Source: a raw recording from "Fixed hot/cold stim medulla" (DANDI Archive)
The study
Live zebrafish larvae are imaged while the water flowing past them is warmed and cooled, to ask how neurons of the medulla represent hot and cold. Optical planes are recorded one after another, each during its own run of the same temperature sequence.

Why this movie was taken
It is one plane (index 5) of many, from fish 73 (6 days post fertilisation, nac -/-; Elavl3-H2B:GCaMP6s), not chosen for its content. The field is aimed at the medulla but may include neighbouring regions. The indicator sits in neuronal nuclei: each small spot is a nucleus, brighter when its neuron is active. One grey panel, 171 frames, 0-1068 s, each a 6.3 s average (15 raw frames), so faster events are blurred. Pixels 0.893 µm; 1.3 px smoothing; fixed contrast, gamma 0.75; no motion or bleaching correction. Speckle is photon noise; focus may drift; the picture may be rotated or mirrored. Approximate temperature: 24.8 °C to 38 s; 20.5 by 82 s; 24.1 by 110 s; 28.8 by 173 s; 32.0 by 226 s; near 31.4 to 307 s; 20.4 by 422 s; 19.1 by 503 s; 23.9 by 545 s; 25.2 by 631 s; 30.5 by 671 s; near 30.9 to 745 s; 26.0 by 817 s; 24.4 by 878 s; 19.9 by 933 s; near 19.4 to 974 s; 27.0 by 1017 s; 25.9 by 1054 s; 27.6 at 1068 s.

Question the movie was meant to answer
Does nuclear fluorescence in this plane change with water temperature or its changes, and if so, in which nuclei and when?

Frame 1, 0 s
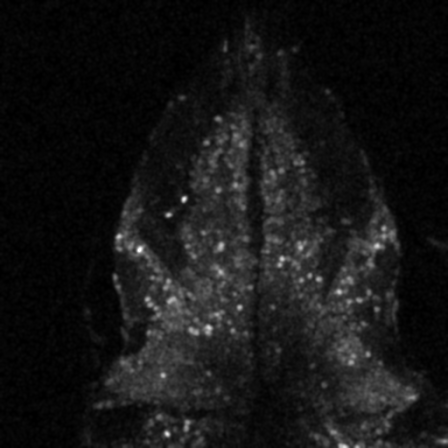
The medulla of a 6-day-old zebrafish larva helps turn skin temperature into swimming. In other larval studies, trigeminal and other somatosensory neurons carry heat and cold signals into the hindbrain, where some neurons follow temperature itself, others follow its rate of change, and still others fall silent on warming. Premotor neurons then adjust swimming and turning. Here the pan-neuronal elavl3 promoter puts H2B-GCaMP6s in neuronal nuclei. Spikes open calcium channels, calcium reaches the nucleus, and the indicator brightens and fades over seconds, so it reports recent firing rather than single spikes. The experiment will cool and warm the water to find which nuclei follow it.

Two columns of medullary neurons flank the dark midline and taper toward what is probably the spinal cord. The dark lateral zones are mostly neuropil, where axons and dendrites meet but few nuclei lie. The densely packed wings at the broad end are probably cerebellum, with midbrain at the edge beyond.

At about 24.8 °C, before the first cooling, most neurons are dim, with scattered brighter nuclei on both sides and two vivid ones within the lateral neuropil. These may be spontaneously active or simply rich in indicator; one frame cannot say, so this is the baseline.

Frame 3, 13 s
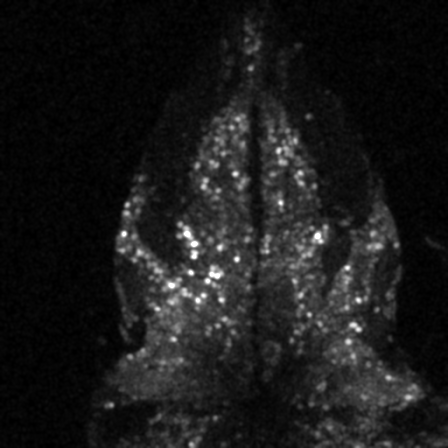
A brief burst of firing and a settling of the tissue overlap in these first seconds. The water is still near 24.8 °C, so temperature is unlikely to drive either. Between 0 and 6 s the optical section moves to a different layer of the hindbrain: the two vivid nuclei in the lateral neuropil vanish, and neuropil and skin outlines change, which calcium alone would not do. Tissue settling, or a small movement by the fish, could explain this.

By 6 s a row of nuclei is bright along the medial border of that neuropil, with a smaller group at the matching border across the midline. By 13 s both groups are brighter still and many more nuclei stand out in the opposite column, while the outlines change much less than in the first step. This later recruitment is therefore probably real firing. Neurons on both sides rising together suggest a shared drive, perhaps arousal as laser scanning begins or an attempt to swim.

The first frame lies at another depth and is a poor nucleus-by-nucleus baseline; later frames before cooling should serve better.

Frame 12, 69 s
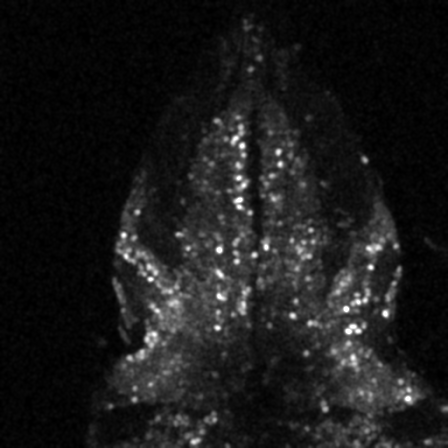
A set of medullary neurons becomes active as the water cools, after a quiet interval. By 25 s most nuclei that were bright at 13 s, including the neuropil-border row, have dimmed. That fits calcium clearing after an early burst, although a last shift in depth could contribute. From 25 s the tissue outlines hold steady, so later brightening is better evidence of firing.

A row of nuclei beside the midline in one medullary column, faint at 31 s, is brighter by 38 s and climbs through 69 s, while fewer nuclei brighten in the opposite column. Other nuclei toward the cerebellum, near the midline and in the lateral bands, join mostly by 63 to 69 s.

This gradual recruitment suggests drive from cooling, or release from warmth-driven inhibition. However, the row's rise begins around or slightly before cooling, so spontaneous or swim-related activity remains possible. Later coolings will test whether the same nuclei return.

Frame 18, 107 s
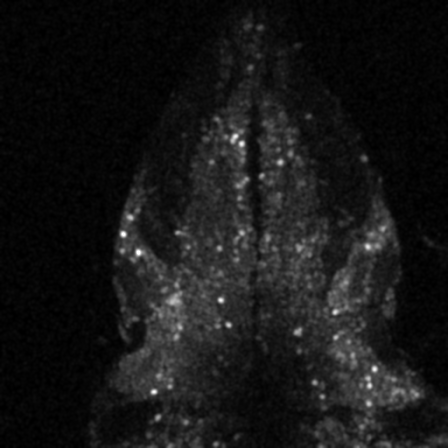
The cold-associated activity spreads through the medulla, peaks as cooling ends, and falls during rewarming. Through 75 to 82 s, while the water nears 20.5 °C, more neurons join in the initially quieter column and toward the cerebellum, making the response more bilateral. The early midline row has begun to dim by 82 s, and many medullary nuclei fade from 88 to 107 s. Tissue outlines stay largely steady, so falling calcium is the likely main cause.

Some of the midline row is dimmer at 88 s than at 69 s, although the water is probably at least as cold. That favours sensitivity to cooling rate, or adaptation, over a pure temperature-level signal, though indicator lag blurs the distinction.

Not all neurons follow this course. A lateral-band pair peaks around 88 s, and several nuclei in the probable cerebellar wing brighten at 88 to 94 s. These could reflect rewarming, delayed network activity or movement; one cycle cannot decide.

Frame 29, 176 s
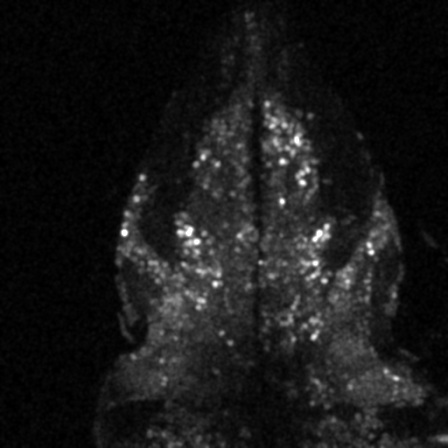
Warming toward about 28.8 °C is accompanied by an abrupt recruitment of a different set of medullary neurons. Until 151 s most neurons stay dim. Some nuclei of the early midline row brighten again at 119 to 138 s, although the water has been rewarmed and is holding near 24.5 °C, which weakens the idea that cooling alone drives them. They dim by 151 s, as warming resumes, flicker back around 170 s and are dark at 176 s.

At 163 s, modest brightening begins in the opposite column toward the spinal cord and in a few nuclei toward the cerebellum. By 176 s, as the ramp levels off, that column is strongly active, and dense clusters light up at the medial neuropil border on both sides. Outlines largely hold, so calcium is the likely main cause.

Such a sharp rise after a gradual ramp suggests a heat threshold or recruitment of a network, perhaps with swimming. The border clusters lie where nuclei brightened together at 13 s, without warming, so arousal or motor drive remains possible here.

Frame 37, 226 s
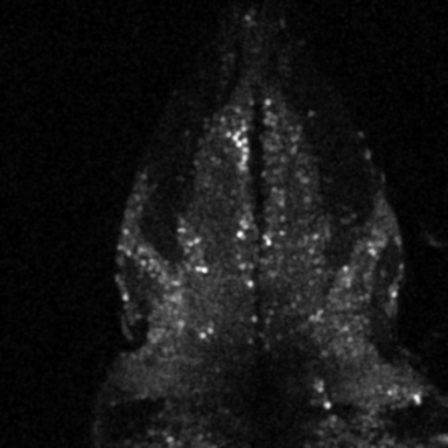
Heating from about 29 toward 32 °C does not hold the recruited medullary neurons in steady activity; they respond in episodes. The border clusters and much of the column that brightened at 176 s are already dim by 182 s. They return by 207 s, now with stronger recruitment in the midline row's own column, remain partly bright at 220 s, and fade by 226 s while the water is still warming. This argues against a simple temperature readout and for intermittent network events, perhaps swimming or struggling whose likelihood rises with heat.

The early midline row is partly opposed to these events: it brightens at 195 to 201 s, is weak at 214 to 220 s, and is strong again at 226 s. Inhibition could cause this, though parts of the row stay bright during the 207 s event, and a small tissue step there may change which nuclei are seen.

A few nuclei behave differently and stay bright across these episodes. A pair near one border cluster switches on at 176 s and holds; a small group beside the midline in the other column, and a single nucleus toward the cerebellum, climb steadily through 226 s. These are better candidates for sustained warmth-related firing.

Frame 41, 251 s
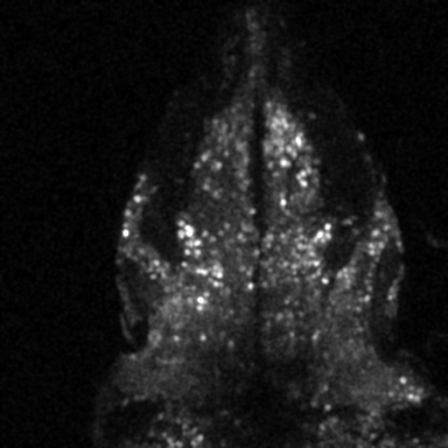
Medullary neurons keep responding in episodes although the water is now holding hot, near 32 °C, so further warming is not needed to trigger them. At 232 s the border clusters and some lateral nuclei of both columns brighten, then fade by 239 to 245 s. At 251 s a much larger recruitment fills the column opposite the early midline row, both borders and parts of the lateral bands. Heat probably raises the likelihood of a network or motor event rather than setting a steady firing rate in these neurons.

The midline row stays fairly bright through 245 s, including at 232 s, then is largely lost at 251 s. Inhibition is possible, but tissue detail also changes slightly at 251 s, mainly on the opposite side, so depth could contribute.

Other neurons hold through these episodes. The pair near one border cluster, a midline nucleus and the single nucleus toward the cerebellum stay bright from 226 to 251 s. The small midline group in the other column weakens from 239 s but remains well above its level before the heat. Sustained heat-related firing in a few neurons therefore remains plausible beside the episodic network.

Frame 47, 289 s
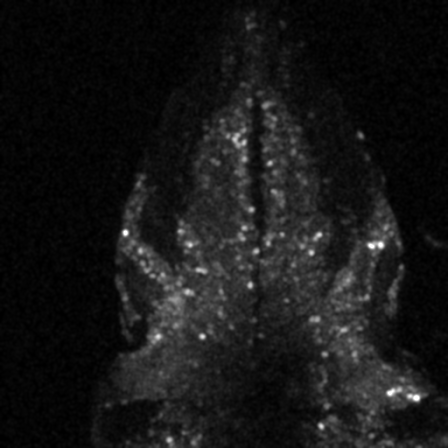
Medullary neurons settle from the large event at 251 s into weaker activity, although the water stays hot, near 31.5 °C. The column opposite the midline row and both border clusters dim by 258 s and more by 264 s, a decline over seconds that fits nuclear calcium clearing after a brief burst. A smaller, more bilateral return at 270 s fades gradually, with the border clusters back down only by 289 s. Steady heat therefore does not hold these neurons active; adaptation or network refractoriness could explain the weaker event, but so could chance timing.

The midline row recovers and is strongest at 283 s, still partly visible at 289 s. It is also visible with the border clusters at 270 s, which weakens my earlier idea of nearly opposite activity through inhibition.

A lateral-band pair beside the neuropil on the opposite side brightens step by step from 264 to 289 s. Meanwhile the few persistent nuclei hold: the pair near one border, a midline nucleus and the nucleus toward the cerebellum stay bright while the bursts come and go. Their steadiness, with little change in outlines, favours firing that follows heat itself.

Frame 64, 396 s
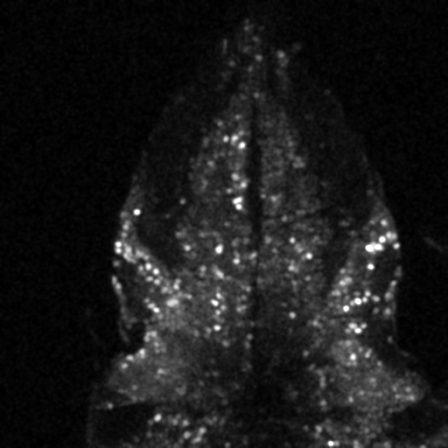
The hot-water bursts stop and cooling again recruits hindbrain neurons gradually, now more strongly and on both sides. Two more bursts light both border clusters and both columns, at 295 s in hot water and at 320 s just after cooling begins; none follows as the water leaves the hot range. Activity is then modest: the early midline row is weak at 327 to 339 s, and the bright group in the probable cerebellar wing fades. By 346 to 358 s, near 28 to 29 °C, that row begins to return. It strengthens through 396 s, near 23.5 °C, while the lateral bands, a file of nuclei toward the cerebellum and some cerebellar nuclei join.

This second progressive rise supports cold or cooling drive over chance activity. Its start after cooling begins suggests a threshold, slow sensory integration or release from heat-driven inhibition. Temperature and its rate remain confounded until the water holds cold.

The heat-associated nucleus toward the cerebellum outlasts the bursts: it stays bright until about 371 s, near 26 °C, and is dim by 390 s. A nuclear pair where one lateral band joins the hindbrain builds through the early cooling, is brightest from about 333 to 377 s and dims by 390 s, fitting a response to early cooling or intermediate temperature.

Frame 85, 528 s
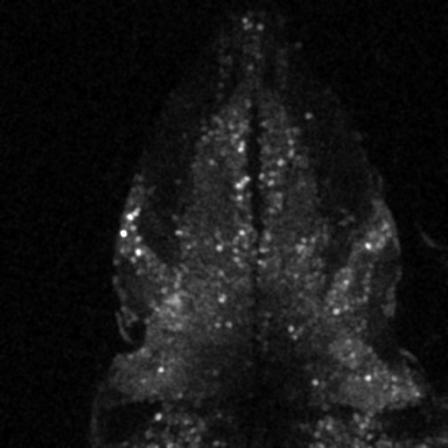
Holding the water cold separates two kinds of hindbrain response. The first group adapts: lateral-band neurons and the file toward the cerebellum are strongest around 415 to 430 s, as rapid cooling ends, then mostly fade by 484 s although the water stays near 19 to 20 °C. Their activity probably reflects cooling rate, or drive that adapts within tens of seconds.

The second group persists. A cluster straddling the midline climbs from about 390 s, is bright by 427 to 440 s and stays so through 515 s, as expected of neurons following cold itself or integrating it slowly. Members of it were also bright near the end of the first cooling, at 75 to 88 s. Much of the early midline row also persists, which weakens my earlier suggestion that it follows mainly cooling rate.

The cluster and most remaining nuclei dim between 515 and 528 s, as rewarming takes the water from about 20.5 to 22 °C, roughly the temperature at which many were brightening during cooling. Direction or recent history therefore matters. Outlines are steady from about 415 to 503 s, so the fading of one group and persistence of the other are probably real firing. They drift once rewarming begins, so depth may add to the cluster's loss.

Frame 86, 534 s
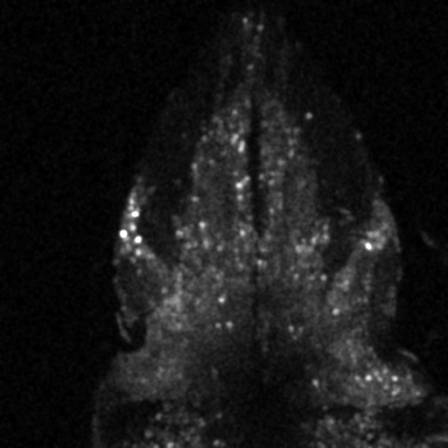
Rewarming now engages a different set of hindbrain neurons while the cold-associated ones continue to fade. With the water probably near 22 to 23 °C and rising, nuclei brighten modestly along the medial neuropil border on both sides, roughly where clusters lit up during the hot episodes. If these are the same neurons, an absolute heat threshold cannot explain them. Warming rate, or swimming and arousal triggered by the change, fits better. Near the midline, several nuclei in both columns dim, although parts of the early midline row persist.

A group in one probable cerebellar wing also brightens within this single 6 s step, recalling the cerebellar nuclei that brightened at the first rewarming, but the opposite wing dims slightly. The lateral band on that dimming side shows a changed set of bright nuclei, and neuropil edges shift, so a slight tilt or depth change may contribute. Persistence of several isolated nuclei argues against a wholesale shift, but this one step cannot establish a rewarming response.

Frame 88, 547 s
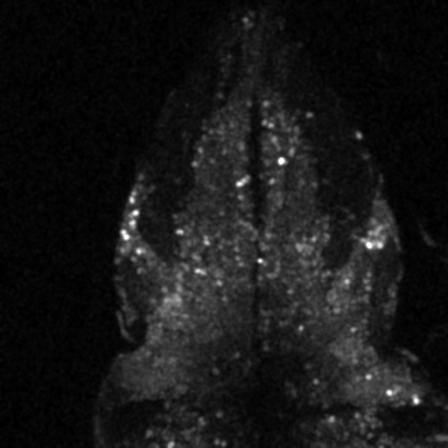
Rewarming now triggers a brief, hindbrain-wide burst of the kind seen in the hot episodes. At 540 s, with the water still only about 23 to 24 °C, neurons brighten together in both border clusters and both columns, most strongly in the column opposite the midline row and where the columns widen toward the cerebellum. This strengthens the case against an absolute heat threshold. The shared drive could be warming rate, or arousal or a swim attempt; without tail recordings these cannot be separated.

The neuropil outlines match between 534 and 540 s, so the rise is probably real firing. By 547 s most of these nuclei are back near their level before the burst. Tissue detail drifts slowly as the water warms but does not jump here, so calcium clearing after a short burst is the likely main cause. Such speed is plausible: nuclear GCaMP3 halves within about 2 s after a short train of spikes (PMC4244806), though GCaMP6s is probably slower. Lateral-band neurons, a pair in the midline row and one vivid nucleus in the opposite column stay bright.

The cerebellar group of 534 s has mostly faded by 540 s, so it was not a sustained rewarming response.

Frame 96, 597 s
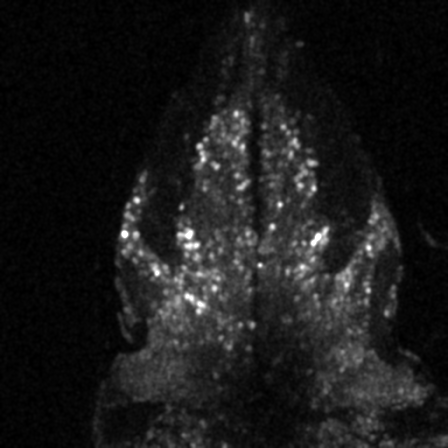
Hindbrain neurons fall quiet for about 40 s, then fire in another widespread burst at a mild, nearly steady temperature. From 553 to 578 s the lateral bands fade, as does the vivid nucleus in the column opposite the midline row, consistent with calcium clearing. The midline-row pair and one border nucleus stay bright, so these neurons do not simply report cold.

By 591 s a few more nuclei brighten in the midline row's column. At 597 s both border clusters, the outer edges of both columns, one lateral band and nuclei toward the cerebellum light up together. The water is probably only near 24 to 25 °C and warming very slowly, so neither heat nor rapid warming is required. This weakens my warming-rate explanation for the 540 s burst and favours spontaneous or motor-related network activity, perhaps swimming, though a delayed rewarming effect remains possible.

Midline tissue detail also changes at 597 s, so movement or depth probably contributes to which nuclei appear.

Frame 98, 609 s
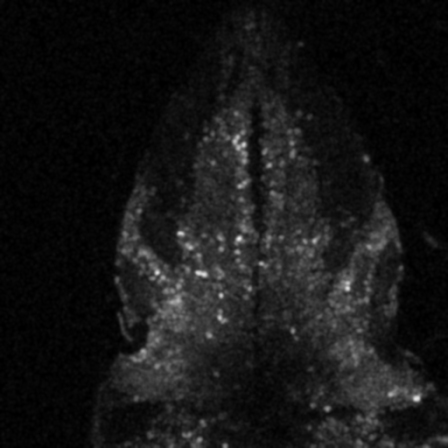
The hindbrain-wide burst ends within about 12 s, while the water stays near 25 °C, so the network quiets without any clear temperature cue. Both border clusters dim by 603 s and again by 609 s, and a vivid lateral-band nucleus holds at 603 s before fading. This stepwise decline fits nuclear calcium clearing after firing stops. Nuclei along the outer edges of both columns are lost almost at once, however, as the neuropil outlines change, so some have probably left the optical plane. Bursts that repeatedly coincide with tissue shifts would fit swim attempts or struggles, though no tail recording confirms this.

The midline-row pair persists throughout, and more of its row stands out by 609 s, as after earlier bursts. A few nuclei at the far edge of one probable cerebellar wing brighten at 603 s and remain bright. They could be firing after the burst, but new detail there may also reflect the depth change.

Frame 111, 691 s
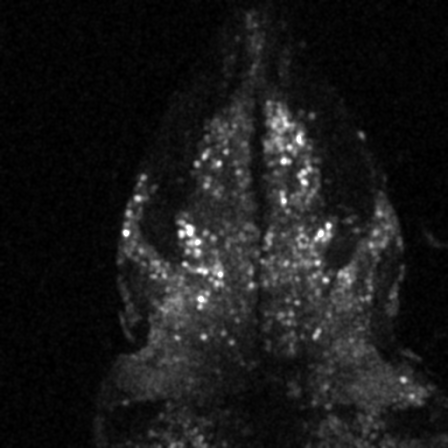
Heating again recruits the episodic hindbrain network, in two strong bursts about 30 s apart. The first comes at 660 s, near 29 °C, with both border clusters and the column opposite the midline row lit almost as strongly as in the next one. It is already fading at 666 s, when a group toward the cerebellum stands out, and most neurons are dim by 672 to 678 s. At 691 s, with the water steady near 30.6 °C, a second burst adds more nuclei in both columns and a file along one lateral band. Recruitment near the temperature of the first heating burst supports heat raising the likelihood of bursts, although the 597 s event shows heat is not required. Largely the same nuclei take part each time, as expected of one network; swimming or struggling remains a plausible link.

The midline row stays bright through 635 s but is much dimmer by 653 s, during warming and before the borders light up. Warmth-driven inhibition or loss of excitation is therefore more likely here than suppression by the burst itself. Tissue detail shifts briefly at 691 s, so depth probably affects which nuclei appear. The single nucleus toward the cerebellum that stayed bright through the first heat switches on again by 666 s and holds.

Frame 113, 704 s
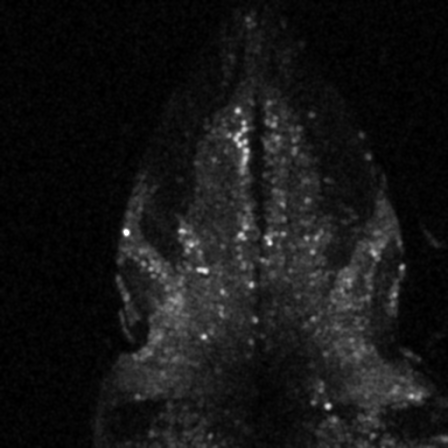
The burst shuts down while the water stays hot, near 31 °C, and the midline row then becomes active again. By 697 s most nuclei in both columns and both border clusters have dimmed. The fall is similar to that after earlier bursts, so calcium clearing probably explains most of it, though tissue detail shifted briefly at 691 s and some nuclei may have left the plane. A pair near one border, the single nucleus toward the cerebellum and one vivid lateral-band nucleus stay bright, showing that some neurons outlast the burst or are bright independently of it.

A small group beside the midline in the other column flares at 697 s and is fading by 704 s. It lies where part of the midline-straddling cluster was bright in the cold, so those neurons are not all driven by cold alone.

The row, indistinct at 697 s, stands out strongly by 704 s. That weakens my 691 s suggestion of warmth-driven inhibition: heat alone cannot keep these neurons silent. Release from inhibition tied to warming, or rebound after the burst, fits better. The persistent bright nuclei argue against a wholesale shift, but a small depth change could sharpen the row's return.

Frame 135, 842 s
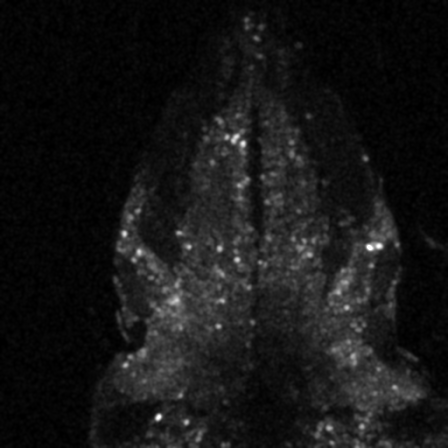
Bursts continue through the hot hold and then give way, during cooling, to a slower response. Both border clusters light up together at 722 s, at 741 to 748 s and again at 766 s, the last while the water is cooling through about 29 °C. The 741 s burst also includes the midline row and many nuclei toward the cerebellum in the row's column, while at 748 s activity is stronger in the opposite column. Tissue detail shifts briefly at 722 s, so depth contributes there.

The midline row is active from 760 s and extends farther toward the cerebellum than at 704 to 729 s. It stays strong through 810 s, near 26 to 27 °C, while the border clusters fade. The row then weakens at 817 to 842 s as cooling slows, although the water is colder. Cooling-rate sensitivity or adaptation fits this better than cold level. The heat-associated nucleus toward the cerebellum stays bright until about 785 s and dims by 798 to 823 s, as in the previous cooling.

A lateral-band pair on the side opposite the row brightens by 785 s and remains vivid at 842 s. The same pair was bright in the earlier coolings. Outlines hold from 798 s, favouring real firing over drift. The pair outlasts the row's decline, so the two groups probably receive different drive.

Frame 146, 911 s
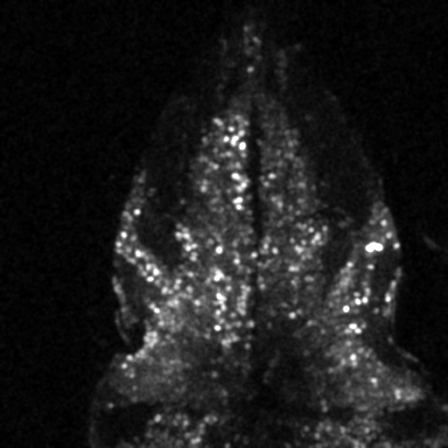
Renewed cooling recruits hindbrain neurons for a third time. While the water drifts slowly from about 25.3 to 24.6 °C, activity changes little through 867 s. By 880 s, as faster cooling begins, the midline row brightens. A file toward the cerebellum on the row's side appears with it, as do lateral-band nuclei, mainly on the opposite side. These persist or strengthen through 898 s with outlines largely steady, favouring firing over drift.

The row was also strong near 27 °C during faster cooling, then weaker in this colder but steadier water, so cooling rate matters; cold level probably adds to it. The lateral-band pair gives the same hint: vivid through 854 s, it dims at 861 to 873 s as the drift slows, then returns to full brightness by 886 s once cooling speeds up.

Between 905 and 911 s, near 22 °C, many more neurons light up abruptly in both columns, both border clusters and the lateral bands. The border clusters therefore do not respond only to heat; the suddenness suggests a motor or arousal burst superimposed on the cooling response. Outlines hold across this step, so depth is unlikely to explain it.

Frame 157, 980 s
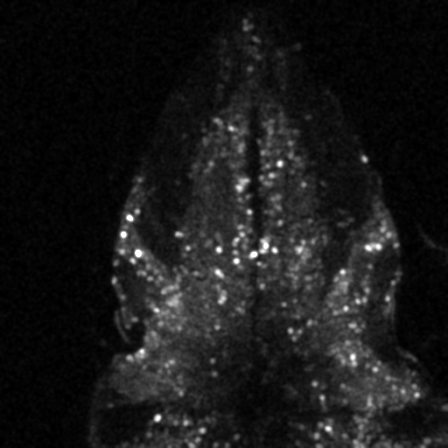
Holding the water cold again separates adapting from sustained hindbrain neurons, much as in the long cold hold. Widespread activity in both columns, the lateral bands and the file toward the cerebellum is strong through 924 to 942 s, as fast cooling ends, then declines gradually through 967 s although the water stays near 19 to 20 °C. This favours cooling-rate drive or adaptation. The decline is slower than most burst endings, so a burst alone, as I suggested at 911 s, is insufficient. The border clusters are more episodic within it: both dim by 917 to 924 s and brighten again at 930 to 936 s before fading, so burst-like events probably ride on the cooling response.

The cluster straddling the midline instead strengthens by 924 to 942 s and remains vivid at 980 s, just after rewarming begins. Its return in a second cold hold, with largely steady outlines, strengthens the case for neurons that follow or slowly integrate cold, rather than a depth artefact. Parts of the midline row also persist.

The lateral-band pair stays vivid through 974 s and begins to dim at 980 s; a few opposite-band nuclei remain bright.

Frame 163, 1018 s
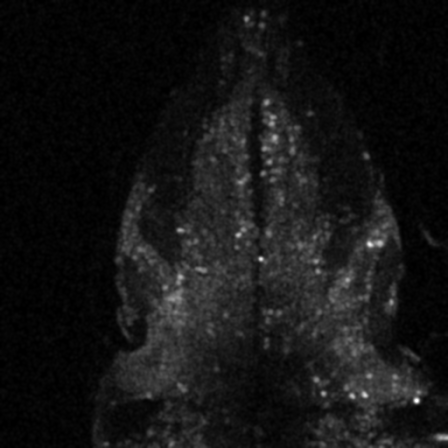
Rewarming shuts down the cold-associated activity in stages, which suggests these neurons lose their drive at different times. The cluster straddling the midline fades first: it weakens by 986 s and is largely gone by 993 s, with the water probably near 22 °C. As in the first long cold hold, its loss soon after rewarming begins fits cold drive being withdrawn, or inhibition by warming. The midline row also weakens, and vivid nuclei in the lateral band on its side last until 999 s, then disappear by 1011 s.

Border nuclei on both sides brighten modestly at 993 to 999 s, as at 534 s, but no hindbrain-wide burst follows, so rewarming does not reliably trigger one. A single nucleus toward the cerebellum peaks from 986 to 1005 s, a more individual transient.

The opposite lateral-band pair dips at 986 s but is fully bright again at 999 to 1005 s, when the water is already warming fast, and is still visible at 1018 s, near 27 °C. Simple loss of cold drive therefore does not describe it. Tissue outlines drift as the water warms, so depth may add to later losses and to the new midline nucleus.

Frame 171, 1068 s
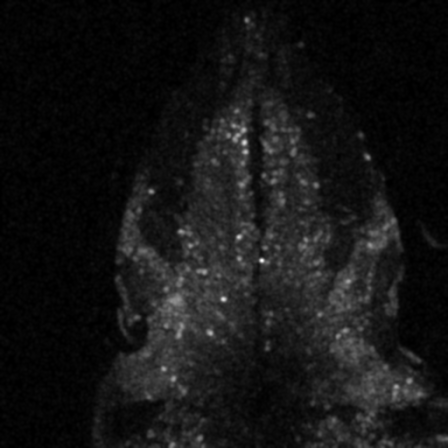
Hindbrain activity passes from one group of neurons to another at mild temperatures, without a hindbrain-wide burst. Beside the midline, a group in the column opposite the early row stays bright as the water slips from about 27 toward 26 °C, strongest around 1037 to 1049 s, then dims by 1062 s. The midline row begins to return at 1062 s and is brighter near the spinal end by 1068 s. Delayed drive from this slight cooling could explain it, but the water is already rewarming, so spontaneous or swim-related activity is as likely. Tissue detail changes a little at 1068 s, so depth may exaggerate the handover.

A short file of nuclei toward the cerebellum peaks around 1049 s with outlines steady, probably a real transient. The lateral-band pair fades by 1024 s, although a single nucleus beside the opposite neuropil appears in the same step, suggesting some depth change.

One midline nucleus brightens from 1018 s, peaks at 1037 to 1049 s and dims a little by 1068 s. It was also bright after the previous rewarming, at about 547 to 591 s, and dim in both heat and cold. It may respond after rewarming from cold, but tissue outlines at those two times also resemble each other, so depth could bring it into view.

